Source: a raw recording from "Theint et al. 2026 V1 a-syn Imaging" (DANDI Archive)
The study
Lewy body dementias involve alpha-synuclein aggregates in cortical neurons and impaired visual perception. Thy1-jRGECO1a mice were injected in primary visual cortex (V1) with alpha-synuclein pre-formed fibrils, which seed aggregates, or a control solution, then imaged awake through a cranial window over the following months, to ask how the pathology affects spontaneous and visually evoked activity.

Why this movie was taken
It is one of many recordings, not chosen for what it shows. Mouse 301, awake and head-fixed, faces a black screen 2 months after injection; the file does not say which injection it got. Two-photon imaging of upper-layer V1; the red calcium indicator jRGECO1a brightens in neurons and their processes when they fire and does not report aggregates. Left: fluorescence. Right: rise above each pixel's 30th percentile in this clip (black 0%, white +159%), smoothed; faint flickering grain is photon noise. The clip is a 59.6 s excerpt of a longer recording: 150 frames, each averaging 4 raw frames taken at 10 Hz (about 0.4 s per frame). Pixels are 1.1 µm. Frames are rigidly aligned; motion in depth remains and bleaching is uncorrected.

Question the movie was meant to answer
Without a visual stimulus, which neurons and processes change in brightness, how often, and are the changes isolated or shared across the field?

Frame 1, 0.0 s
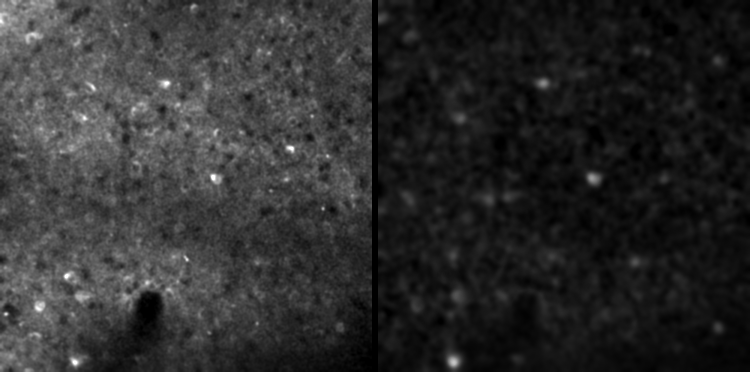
The tissue is upper-layer V1 of an awake mouse, where excitatory pyramidal neurons are embedded in a dense felt of dendrites and axons. The Thy1 promoter drives jRGECO1a mainly in pyramidal cells (PMC6181368). When one fires, voltage-gated channels admit calcium, which binds the sensor and brightens it. In V1 of such mice the signal halves within about 0.11-0.18 s (PMC6181368), so a cell that stops firing can look nearly dark one 0.4 s frame later, and a frame reports bursts better than single spikes. Processes of many cells blend into the grainy neuropil, and the small dark gaps are probably nuclei, unlabelled cells or capillaries. The large dark oval is probably a surface or penetrating vessel shadowing the tissue beneath it.

With only a black screen, activity should come mostly from recurrent cortical input, thalamic drive and behavioural state such as arousal or running. The recording asks whether cells fire alone or together; alpha-synuclein seeding could alter this, but this mouse's injection is unknown.

At this moment few cells are active. Only a few compact, soma-sized spots stand clearly above baseline, notably one near mid-field and one near the edge of the imaged field beyond the vessel, with a weaker one farther up. They are scattered, but the neuropil between them is already raised by roughly 8%, so some common input may be arriving. Some bright static puncta show no matching rise, and may be indicator accumulated in lysosomes, as known for jRGECO1a (PMC4846379).

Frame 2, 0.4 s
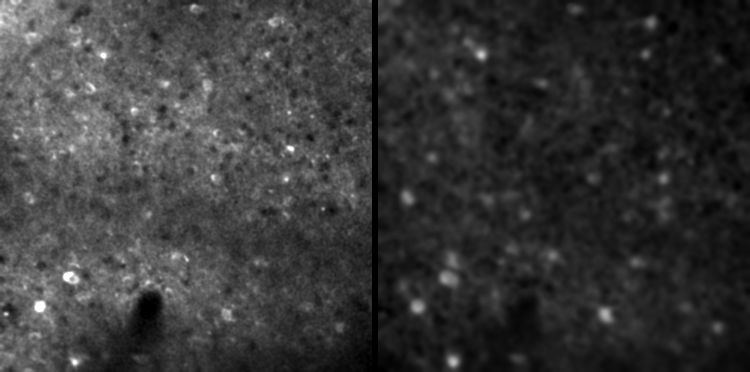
A different and larger set of neurons is now active, and the field as a whole is brightening, so the network is entering a shared rise. Near the vessel, two cell bodies brighten strongly, one as a ring because the sensor is largely kept out of the nucleus, and another lights up on the vessel's far side. More somata rise toward the upper field, and the gain of calcium within one 0.4 s frame suggests short bursts.

Meanwhile the mid-field cell and the weaker one above it fall part of the way to baseline, consistent with firing having slowed and calcium being cleared, while the cell near the field edge stays high. Neuropil signal doubles its rise to about 17% across the field. In V1 such neuropil signals sum many axons and dendrites and are coherent over at least 200 µm (PMC5519560), so common synaptic input is probably growing even though most individual cells remain dim. Several static puncta hold steady, which argues against a large shift in depth.

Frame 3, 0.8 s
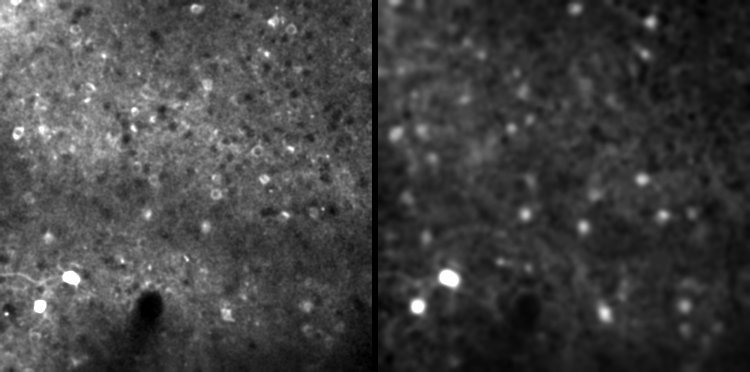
The network reaches a strong field-wide event. Neuropil signal stands about 25% above its resting level, and roughly a third of the hundred or so sites that brighten during the clip are active together, which points to common synaptic input reaching the whole field. The two neurons left of the vessel fire hardest, with calcium building up faster than pumps and exchangers can clear it. The one that was a ring at 0.4 s now looks filled, probably because its cytoplasmic signal saturates the display and spills over the nucleus. A thin neurite running from it to the field edge has appeared, consistent with spikes invading the cell's own dendrite or axon and opening calcium channels there.

Even so, the active set turns over: scattered mid-field somata rise and the cell beyond the vessel climbs, while the cell near the field edge loses about two thirds of its signal and the brightest upper-field spot about a third. With a half-decay well under 0.2 s in such mice (PMC6181368), losses of this size within a frame need nothing more than an end to firing. Dark gaps and static puncta keep their outlines, so any movement in depth is small.

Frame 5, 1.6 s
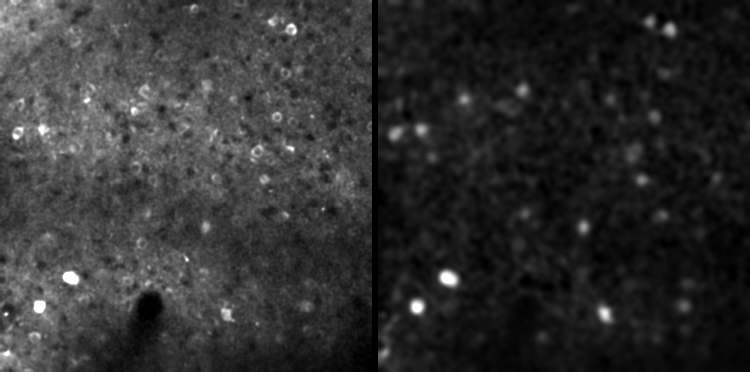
The shared component of activity is subsiding while a few neurons stay strongly active. Neuropil signal falls from about 25% above rest to 20% at 1.2 s and 10% at 1.6 s. That is slower than jRGECO1a's half-decay of under 0.2 s in such mice (PMC6181368), so common synaptic input is probably tapering off rather than stopping at once.

The two neurons left of the vessel and the one beyond it stay bright for more than two frames, which with so fast a sensor implies continued firing; display saturation hides any partial decline in the pair. The neurite is fainter at 1.2 s and gone by 1.6 s, although its soma remains bright, as expected if thin processes clear calcium faster than somata or spikes invade them less reliably. Several mid-field cells fade as rings emerge elsewhere, including one in the upper field, so different cells join at different times. One upper mid-field cell builds up over three frames, peaks at 1.2 s and then falls away, a brief burst inside the larger event.

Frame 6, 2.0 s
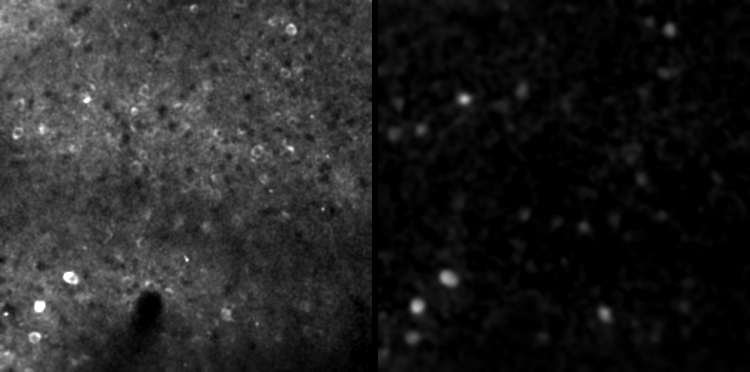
Most of the active population is now clearing calcium, and the network is returning toward the quiet it started from. The two strongly firing neurons left of the vessel drop below display saturation but stay well above baseline. The nearer one shows its dark nucleus again, as expected when cytoplasmic signal falls. The cell beyond the vessel declines alongside them, so their bursts have probably ended or slowed, with pumps, exchangers and calcium unbinding from the sensor setting the decay. The mid-field cell and the upper-field pair fall further, and neuropil signal drops again, consistent with waning shared input.

Against this trend, a compact spot in the upper field brightens, and a ring-shaped soma below the two strong cells rises, suggesting independent firing. Some sharp rings fade while others and several static puncta hold, so a small depth shift may add to individual changes but does not readily explain these opposite ones.

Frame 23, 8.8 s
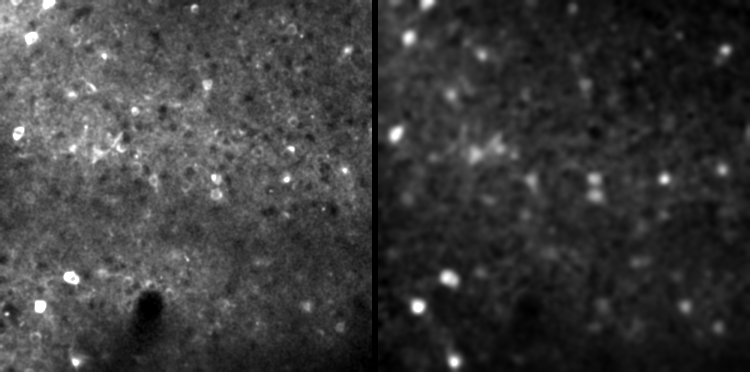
The network has moved from separate bursts by single neurons into another field-wide event, nearly as strong as the one at 0.8 s. In between, the neuron just left of the vessel burst again by 3.2 s and returned near baseline by 4.4 s, so its decline at 2.0 s was a pause rather than the end of its activity. Its lower neighbour fired separately, peaking at 5.2 s while the upper one rose only weakly. Another cell above them peaked at about 4.8 s, and by 6.4 s the field was nearly silent.

A few cells flicker at 7.6 s and fade again. Between 8.0 and 8.8 s, many scattered somata brighten together, including both strong cells left of the vessel, while neuropil signal rises about 21% across the field. Branched processes light up in the left mid-field, probably dendrites of one or more firing pyramidal cells, through back-propagating or local spikes. Common input, perhaps linked to arousal or movement, is the likeliest driver. The dark gaps and ring outlines around these branches stay put, so focus change is unlikely to have created them.

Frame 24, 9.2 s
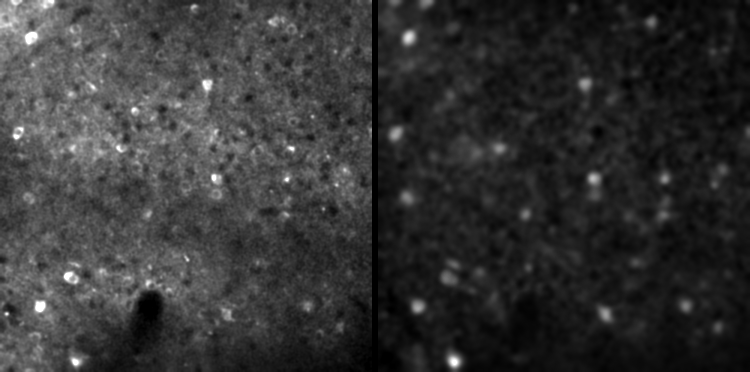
The shared event is already subsiding as common input wanes and calcium leaves the sensor. Neuropil signal falls from about 21% to 15% above rest. Both strong cells left of the vessel dim, the upper one more, and its dark nucleus is clear again. The cell near the field edge and one in the upper-left field stay as bright as before, which points to continued firing because jRGECO1a would otherwise have faded.

The branched processes in the left mid-field vanish within one frame, leaving a diffuse glow beside one bright crescent-shaped soma. Fine dendrites extrude calcium quickly through their large surface, and in such mice the sensor halves in under 0.2 s (PMC6181368), so an end to dendritic spikes is enough to explain this. The dark gaps around them do not change, which makes a slip out of focus less likely. Several upper-field somata also go quiet while cells beyond the vessel and at the left edge gain or hold signal, so the event ends at different times in different cells.

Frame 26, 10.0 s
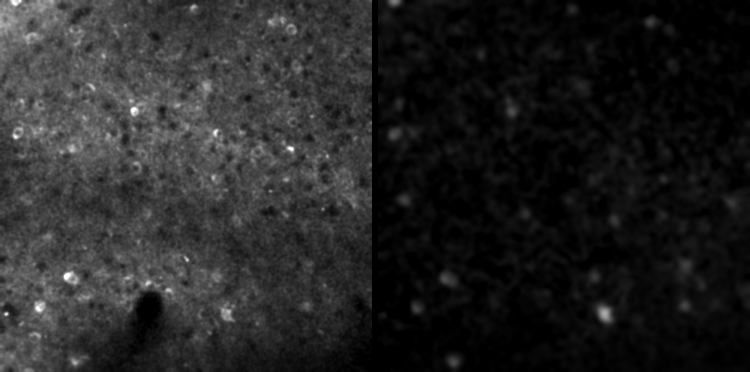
The shared event has ended and the network is quiet again, apart from one clear holdout. Neuropil signal steps down across the field at 9.6 s and again at 10.0 s, a gradual course that fits waning common input more than the sensor's own faster decay. The cell near the field edge fades in similar steps, and the lower of the two cells left of the vessel dims too, so their firing has probably stopped or slowed. The upper one holds a modest signal.

The cell just beyond the vessel instead stays active and brightens slightly as its neighbours decay, so it probably keeps firing on its own input. A small soma in the upper-left field also rises weakly.

The upper mid-field cell still shines at 9.6 s and nearly vanishes by 10.0 s. That loss, to about a quarter in 0.4 s, is what jRGECO1a clearance predicts in these mice once a burst stops (PMC6181368).

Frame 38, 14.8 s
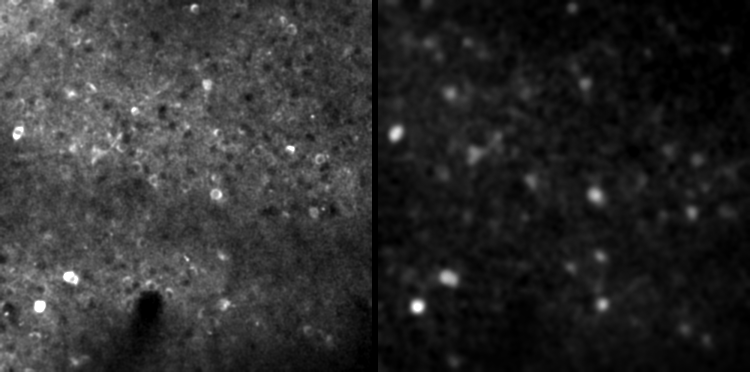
The network has produced a further shared event, weaker than the two before it, after a small wave of activity and a near-silent pause. The cell beyond the vessel is quiet by 10.8 s. At 11.6 s neuropil signal rises by about 9% and several somata brighten, one with a thin neurite. From 12.0 s the upper of the two strong cells left of the vessel bursts, peaking at 12.4 s while the lower barely responds, so they do not always share input. Both then sit near baseline at 14.0 s.

Within the next 0.8 s, both fire with the left-edge cell, a mid-field cell and scattered others as neuropil brightens by about 10%, less than half the rise at 8.8 s. This favours a modest common drive, perhaps arousal. Branched processes reappear in the left mid-field, in the same shape as at 8.8 s and with the same dark gaps around them. The same dendrites have therefore probably been recruited twice by shared input; a slight body movement bringing them into view is a weaker alternative.

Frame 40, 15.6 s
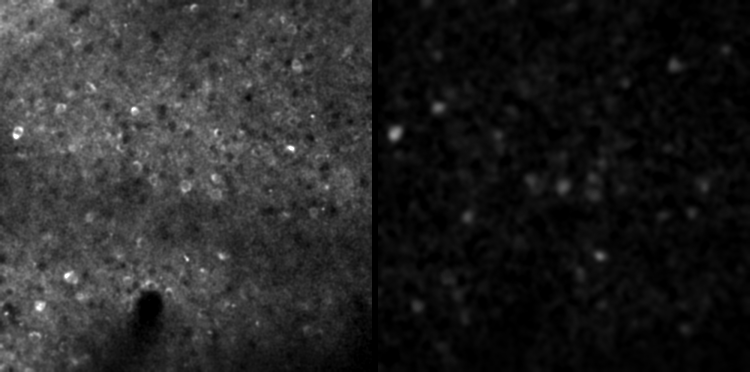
The weaker shared event is ending, and the cells leave it at different times. Both strong neurons left of the vessel lose most of their signal by 15.2 s and are near baseline by 15.6 s, while neuropil signal falls mainly in the second step. Their first drop is no faster than jRGECO1a decays in these mice (PMC6181368), so both probably stopped firing before the common input did.

The left-edge cell declines but remains well above baseline, which implies some continued firing. In mid-field, the brightest soma fades in two steps as a neighbour rises as a clear ring. Two other somata brighten only at 15.2 s and then weaken, perhaps responding late to the same drive.

The left mid-field dendrites fade segment by segment, with one side outlasting the other, as expected if calcium persists longer in one branch. The gaps between cells keep their outlines, so these late risers and losses are probably real differences in timing.

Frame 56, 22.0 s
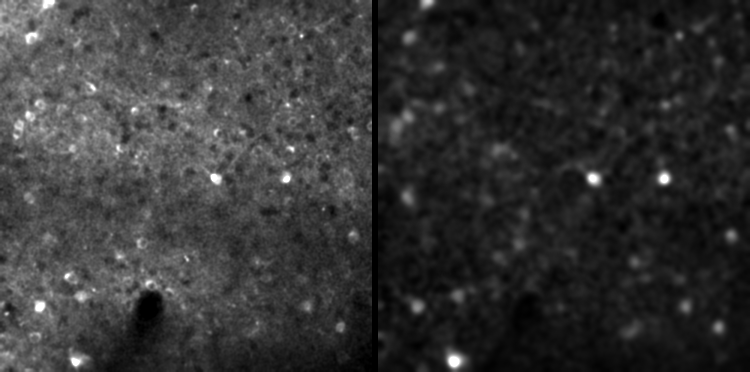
The network has built a strong shared event after a partial revival and another near-silent pause. At 16.4 s both strong cells left of the vessel rise together; the lower is already back down at 16.8 s, when the upper one peaks, so they share an onset but not the length of their bursts. The left-edge cell falls, then rises again at 18.4-18.8 s as most others quiet, so it probably fires on its own input. By 20.0 s almost nothing is active.

Between 20.8 and 22.0 s, neuropil signal climbs to about 18% above rest across the field but not inside the vessel's shadow, pointing to widespread synaptic and dendritic calcium. Two mid-field somata, one with thin processes leading from it, and the field-edge cell below the strong pair brighten most. The lower strong cell joins at 21.6-22.0 s while the upper one stays out, the reverse of 12.4 s, so successive events recruit different subsets. Small static puncta hold steady, which favours a real difference in recruitment over a change of focus.

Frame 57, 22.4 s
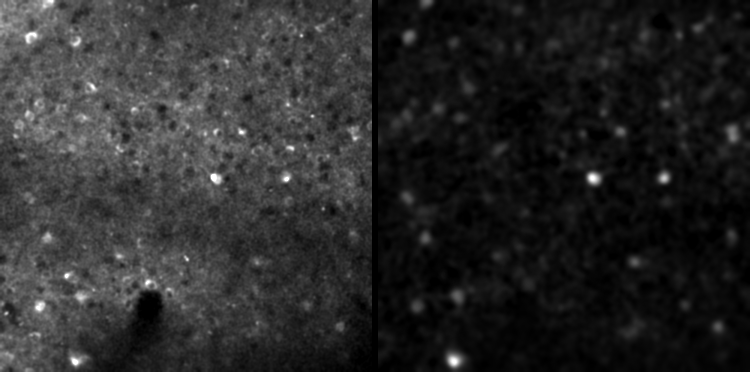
The shared event is breaking up: common input is waning while the most strongly driven neurons keep firing. Neuropil signal falls from about 18% to 8% above rest within one 0.4 s frame, and the cluster of somata near the left edge dims with it. The left of the two bright mid-field cells and the field-edge cell below the strong pair keep nearly all their signal, which the fast sensor would have lost had they stopped; the right mid-field cell falls by more than a third.

The thin processes of the left mid-field soma nearly vanish while the soma stays bright, the same order seen at 1.6 s. Fine dendrites, with more membrane per volume, extrude calcium faster, so they empty first when firing slackens.

A few cells rise against the trend, including one near the right edge and one in the lower-left field. They may be late responders, since the dark gaps around them keep their shape.

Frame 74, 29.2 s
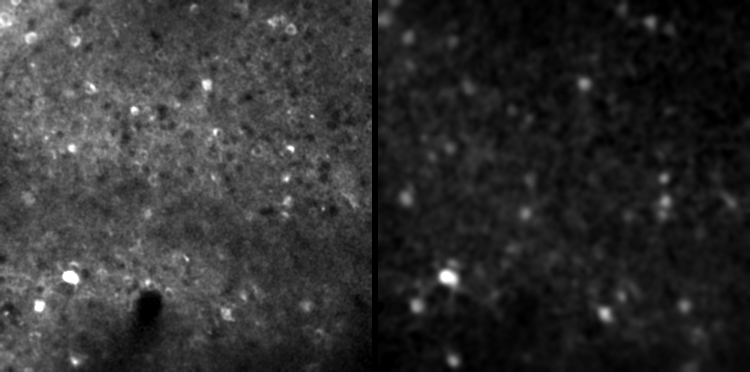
The network has passed through a secondary burst and a lull into another shared event. The two bright mid-field cells sag by 22.8 s, the right one to about a third, then burst again at 23.6 s together with the field-edge cell and an upper-left cell, as neuropil rises about 8%. The thin process of the left mid-field soma brightens again with this second burst, which links it to that cell's firing. Both then decline. As the field quiets, a neuron on the vessel's rim is active from 24.0 to 25.6 s, an upper-right cell peaks at 26.8 s, and the right mid-field cell rises again from 27.6 s with few others, so single cells still fire on their own input.

By 29.2 s, neuropil signal rises broadly to about 16%. The lower strong cell left of the vessel leads, active from 28.4 s; the upper one, silent at 22.0 s, saturates the display only at 29.2 s, when one beyond the vessel also joins. The left mid-field cell dominant at 22.0 s stays dim, and the left mid-field dendrites do not clearly reappear. Shared drive, perhaps arousal, has so far returned every 6-8 s with changing participants.

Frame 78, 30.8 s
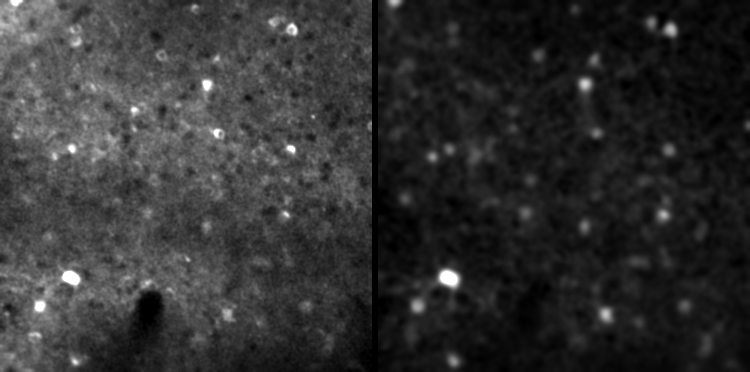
The shared event has two peaks, so common input probably arrives twice within a second. Neuropil signal reaches about 23% above rest at 29.6 s, dips to 14% at 30.0 s and returns to 20% at 30.4 s. Both strong cells left of the vessel follow it: the upper one falls from display saturation to a dim ring by 30.0 s and saturates again by 30.4 s, when thin neurites leading from it reappear, and the lower one recovers over the next two frames. Several upper-field somata dim and return with them.

A fall of this size within 0.8 s is well within jRGECO1a's decay in these mice (PMC6181368), and at 30.0 s the dark gaps and bright puncta around the strong pair are as sharp as before, with the upper cell's ring still in focus. A brief pause in firing therefore explains the dip better than loss of focus, though a slight depth shift at 30.8 s is possible.

The field-edge cell below the strong pair stays at saturation from 29.6 to 30.4 s, through the dip, and then falls. It probably fires on additional input of its own.

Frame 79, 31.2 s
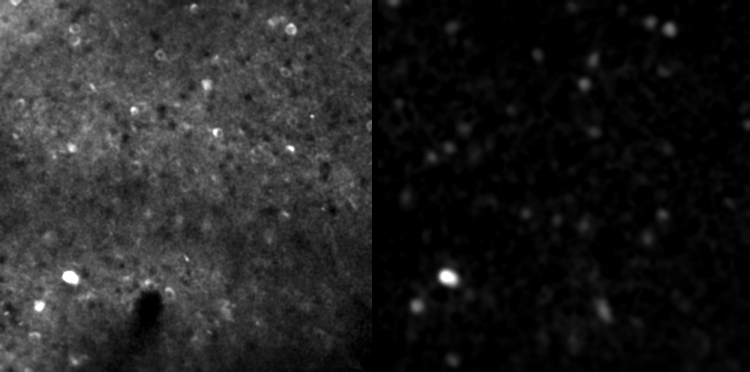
The shared event is ending, leaving one neuron far above the rest. Neuropil signal falls across the field from about 17% to 4% above rest within 0.4 s and most somata dim with it, including the upper mid-field cell, two or three lower mid-field cells and the cell beyond the vessel. The likeliest cause is withdrawal of common input, with jRGECO1a releasing calcium faster than new spikes replace it.

The upper strong cell left of the vessel stays at display saturation. Because the sensor halves in under 0.2 s in such mice (PMC6181368), this cell is probably still firing on input its neighbours no longer share. Its lower neighbour holds a modest signal.

A faint process below the upper mid-field cell also disappears while the soma only weakens, as fine dendrites do when they clear calcium first. The network thus drops out of the event within a single frame, much faster than it left the one at 0.8 s.

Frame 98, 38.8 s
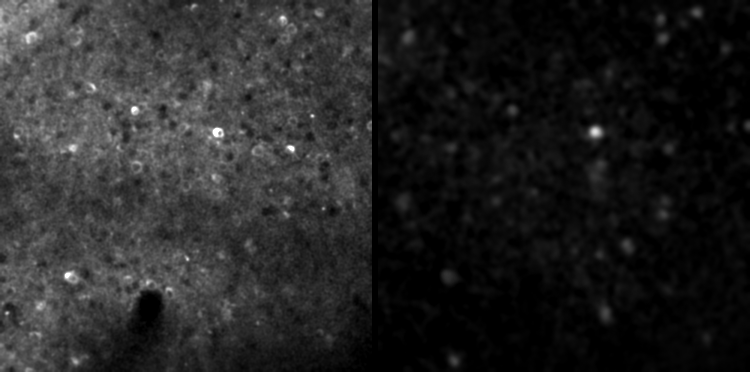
The network has left the shared event and become much quieter, with activity now carried mostly by single cells. The upper strong cell left of the vessel fades over about 2 s, from saturation at 31.2 s to near baseline by 33.2 s. That is far slower than jRGECO1a clears in these mice (PMC6181368), so its firing probably tapered rather than stopped. At 33.6 s, two somata near the right edge and one in mid-field are active against low neuropil signal, and most of this is gone by 35.2 s, suggesting brief, separate firing.

From 37.6 s, a ring-shaped upper mid-field soma brightens in two steps, peaks at about 38.4 s and is still by far the strongest cell at 38.8 s. Its sharp ring and a steady nearby punctum favour real calcium entry. The upper strong cell adds a moderate burst at 38.0 s. Neuropil signal fluctuates by only 4-7%, no more than between earlier events, and two or three sites are active at once, so this is an individual burst rather than a shared event. The 6-8 s recurrence of shared events has lapsed.

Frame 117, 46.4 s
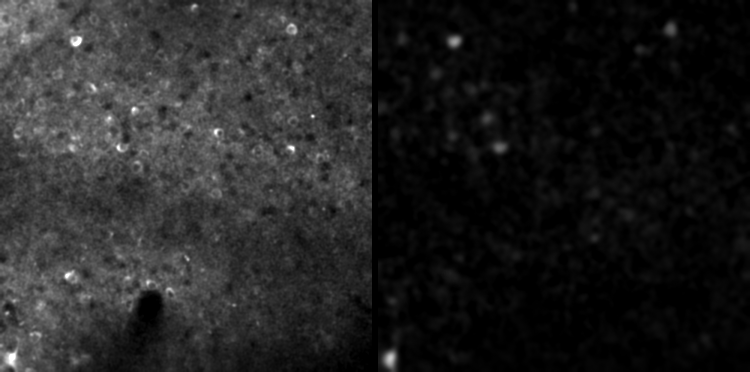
The network stays in scattered firing by individual cells, with little common input. The dominant upper mid-field soma fades by 40.0 s, more slowly than jRGECO1a alone would, so its firing tapered off. A faint neuropil rise of about 5% at 41.2 s is gone by 42.0-42.4 s, and another at 46.4 s is no larger.

The clearest activity is in an upper-left soma, which fires in repeated, separate bursts: it peaks at 41.2 s, is near baseline by 42.4-43.2 s, bursts again at 44.8 s, falls, and bursts more strongly at 46.0 s. Its ring outline stays visible while its signal is low, which favours repeated calcium entry over focus change. A soma in the lower-left corner starts to brighten at 46.0 s and is strong at 46.4 s, beside weaker mid-left and upper-right cells.

The strong pair again separates, weakly: the lower cell rises at 41.2 s, the upper modestly at 44.0-44.4 s. Both remain far below the bursts they showed in the first half minute, while bleaching lowers the resting signal by only a few per cent.

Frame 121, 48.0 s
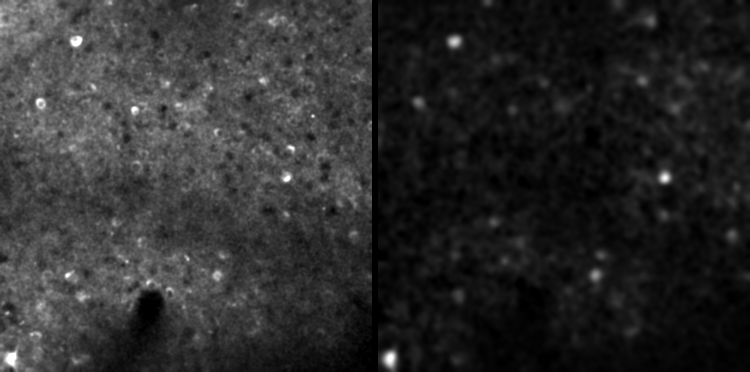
The network drops back into near silence and then starts its first clear shared event since 30 s, so the activity at 46.4 s was not its build-up. By 47.2 s neuropil signal is minimal, and the upper-left soma and lower-left corner cell have dimmed. Both rebound sharply at 47.6 s, the upper-left cell almost to display saturation, as neuropil signal begins to rise mainly in the upper and right field. By 48.0 s that rise is broader and reaches about 15%, and a soma in the right mid-field brightens in two steps. A cell to the right of the vessel and another at the upper left also join, while the first upper-left soma already declines.

Common input probably arrives while individual cells burst on their own timing. The corner cell's loss of two thirds of its signal between 46.4 and 46.8 s fits jRGECO1a clearance in these mice (PMC6181368). The right mid-field soma's progressive rise beside a steady punctum favours real calcium entry. About 18 s separate this event from the one at 30 s, against 6-8 s between earlier ones, so shared drive has become rarer and follows no fixed rhythm.

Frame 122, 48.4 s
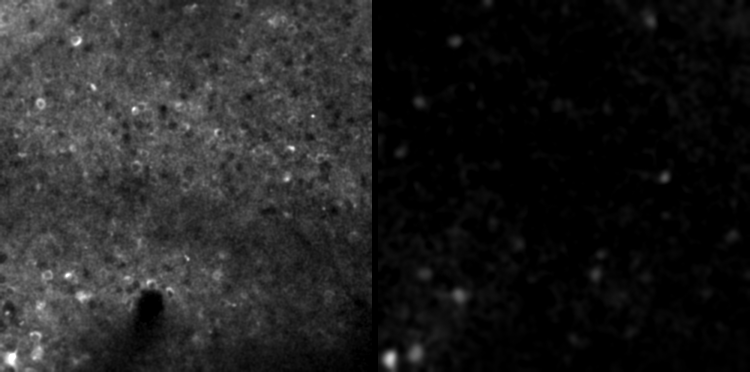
The shared event collapses within 0.4 s of its broad phase, making it one of the briefest so far, while a local group of neurons between the lower-left corner and the vessel stays or becomes active. Neuropil signal drops from about 15% to 4% above rest, so common input has probably ended. The upper-left soma and the right mid-field soma lose most of their rise but stay a little above baseline, as cells do when firing stops and calcium is still being cleared.

The corner cell instead stays bright, a neighbour beside it rises, and a soma left of the vessel strengthens. They may share local input or respond late to the same drive.

Losses of about 70% within a frame, as in the upper-left and right mid-field somata, match jRGECO1a's fast decay in these mice (PMC6181368), and an upper-field punctum holds, so there is no need to invoke a change of depth. The corner cell's persistence points to continuing spikes.

